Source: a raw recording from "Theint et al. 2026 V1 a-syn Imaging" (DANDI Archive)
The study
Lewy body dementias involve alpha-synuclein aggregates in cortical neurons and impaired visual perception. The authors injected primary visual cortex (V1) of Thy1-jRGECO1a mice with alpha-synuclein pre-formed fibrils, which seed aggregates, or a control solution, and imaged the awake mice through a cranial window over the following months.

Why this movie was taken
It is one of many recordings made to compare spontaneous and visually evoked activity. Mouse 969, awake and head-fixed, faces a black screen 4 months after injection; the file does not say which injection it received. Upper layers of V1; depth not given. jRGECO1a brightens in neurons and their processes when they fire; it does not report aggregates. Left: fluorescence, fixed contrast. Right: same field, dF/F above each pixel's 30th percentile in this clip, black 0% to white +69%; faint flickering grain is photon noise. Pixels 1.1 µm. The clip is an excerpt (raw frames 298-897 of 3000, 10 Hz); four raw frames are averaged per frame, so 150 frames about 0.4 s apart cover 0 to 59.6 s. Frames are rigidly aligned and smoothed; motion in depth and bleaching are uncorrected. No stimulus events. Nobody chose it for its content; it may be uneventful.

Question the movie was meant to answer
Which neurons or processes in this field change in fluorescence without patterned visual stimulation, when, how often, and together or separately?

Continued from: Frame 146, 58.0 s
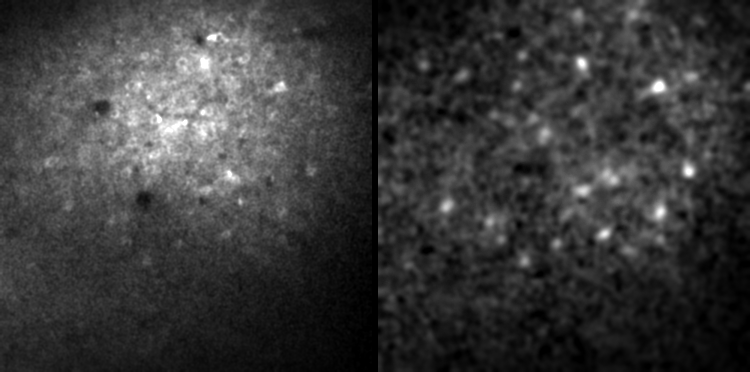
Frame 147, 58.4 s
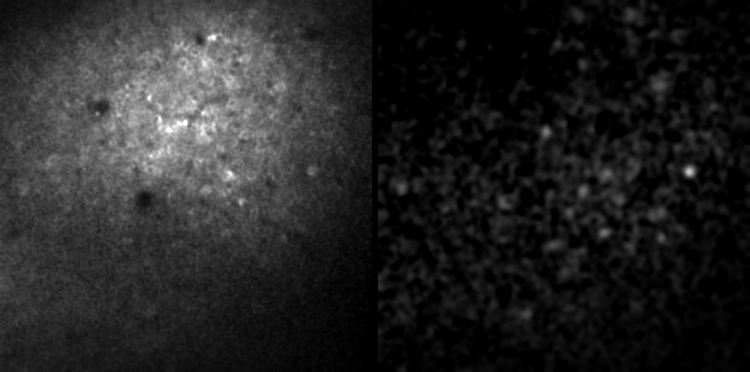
The loose coactivation at 58.0 s collapses within one frame, leaving one right-flank neuron clearly raised. The upper-right soma drops from the strongest signal to a faint, broad patch at about a third of its peak and loses its dendrite-like streak, while the soma below the upper vessel gap falls to about a fifth. Falls of this size in 0.4 s are what calcium clearance should give in these mice, where the indicator's signal halves in 0.11–0.18 s (PMC6181368), if the spiking stopped soon after 58.0 s. The haze falls across most of the field, most deeply in the upper part, and the dark line stands out more clearly as it does, so a shared drive to cells and neuropil probably ended together; a change in illumination could add to it.

The right-flank soma stays raised against this fall, at about two-thirds of its earlier signal, suggesting continued spiking. Its lower neighbour fades to a faint patch, so any shared input did not give the pair equal durations. Weak residual spots left of the dark line and below the labelled centre argue against complete silence.

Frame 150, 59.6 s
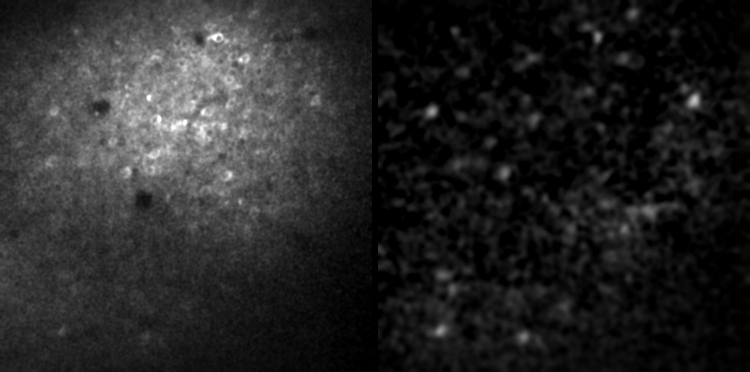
The network closes the clip by firing in one short overlapping group, then passing activity to other cells. The right-flank soma weakens to about a third of its peak by 58.8 s, when a soma right of the fine dark line rises; it holds at 59.2 s and is near baseline by 59.6 s. At 59.2 s a soma above and to the left of the lower vessel gap and an upper-left soma become the brightest cells within one frame, far above the modest haze, so spike bursts are likely, perhaps under shared input. The first is one of the three neighbours that fired together at 47.2 s, not the ring-shaped soma directly above the gap. The second is the cell that burst at 56.8 s, firing again after about 2 s.

Their endings differ a little: at 59.6 s the first keeps about 40% of its signal and the second about 23%, both within ordinary calcium clearance. Somata left of the left vessel gap, on the far right flank and in dim tissue now lead. Inactive cells change little, so these are probably further separate firing events. Overall, staggered, recurring single-cell firing is better supported here than network-wide synchrony, with occasional small groups rising together.

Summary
Upper-layer V1 fires without patterned input through recurrent connections, thalamic input and behavioural state. Spikes admit calcium, jRGECO1a brightens, and the signal fades as calcium is cleared, halving in about 0.11–0.18 s in these mice (PMC6181368). Here strong activity passed among single somata and small groups, most raised for about 0.4–1.2 s. Clear bursts occurred in a far-right soma (2.8–4.0 s), an upper soma and one right of the fine dark line (22.4 s), that second soma again (24.4 s), then an upper-right soma (24.8 s). Three neighbouring somata left of the dark line and above the lower vessel gap fired together at 47.2 s, and an upper-left soma burst at 56.4–57.2 s. The widest coactivation came at 58.0 s. At 20–22.4 s and 33.6 s haze rose more in labelled than in dim tissue, as neuropil activity should. Lulls near 8.8, 17–18, 26, 36, 42, 49 and 53–56 s lowered even poorly labelled tissue, so they are not secure silence. Inactive cells, vessel gaps and the dark line mostly kept their appearance from frame to frame; a small focal shift is supported at 57.6 s and possible near 33 s, but not as a general cause of the cell signals.

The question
The movie answers much of this. Which and when: many separate somata, compact spots and one probable dendrite (58.0 s) rose at staggered times. How often: about 105 sites passed roughly 38% dF/F in the minute, 44 of them in two or more episodes. The ring-shaped soma just above the lower vessel gap rose about eight times (near 0, 4, 7, 11, 20, 34, 48 and 50 s); its left-hand neighbour fired at 47.2 and 59.2 s. These are counts of visible rises, not spike rates. Together or separately: mostly separately, with more clustering than random timing would give. Small groups rose together at 12.0, 32.0, 47.2–47.6 and 58.0 s, and pairs at 50.0 and 59.2 s. No secure network-wide synchrony appears. Pathology cannot be inferred.

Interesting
1. A few distant cells rose together repeatedly: two upper-left to left somata and a right-flank soma at 32.0, 33.6 and 34.8 s, and a far-right soma with the compact spot by the dark line at 2.8, 30.0 and 31.2 s. Shared input could explain this, and a slow, slight focal drift could add to it. Confidence: moderate on recurrence, low on cause. Test for the same groups in longer recordings with a calcium-independent fluorophore.

2. Field-wide dips recur roughly every 5–10 s, without a clear rhythm, and similar fluctuations occur in another recording of this mouse and in another mouse. V1 neuropil fluctuates coherently over at least 200 µm (PMC5519560), so arousal-linked neuropil lulls could cause them; illumination, detection or blood-volume changes could too. Since landmarks stay in focus, movement in depth is less likely. Confidence: high that they recur, low on cause. Test against pupil, running, vessel diameter and a calcium-independent fluorophore.

3. A compact spot left of the upper centre stays bright throughout, at about 1.4 times its surroundings, with little dF/F of its own. It could be a vertical dendrite or indicator in lysosomes, which jRGECO1a is known to fill (PMC4846379, PMC6181368). Confidence: high that it persists, low on identity. Test with a depth stack and lysosomal staining.

4. A soma deep in the dim tissue is modestly raised at the same place at 30.0–30.4 and 59.6 s, so poorly labelled regions probably contain active neurons. Weak expression or poor optical access could explain the dimness. Confidence: moderate on recurrence, low on cause. Test with volumetric imaging and post-mortem jRGECO1a and phosphorylated alpha-synuclein staining.

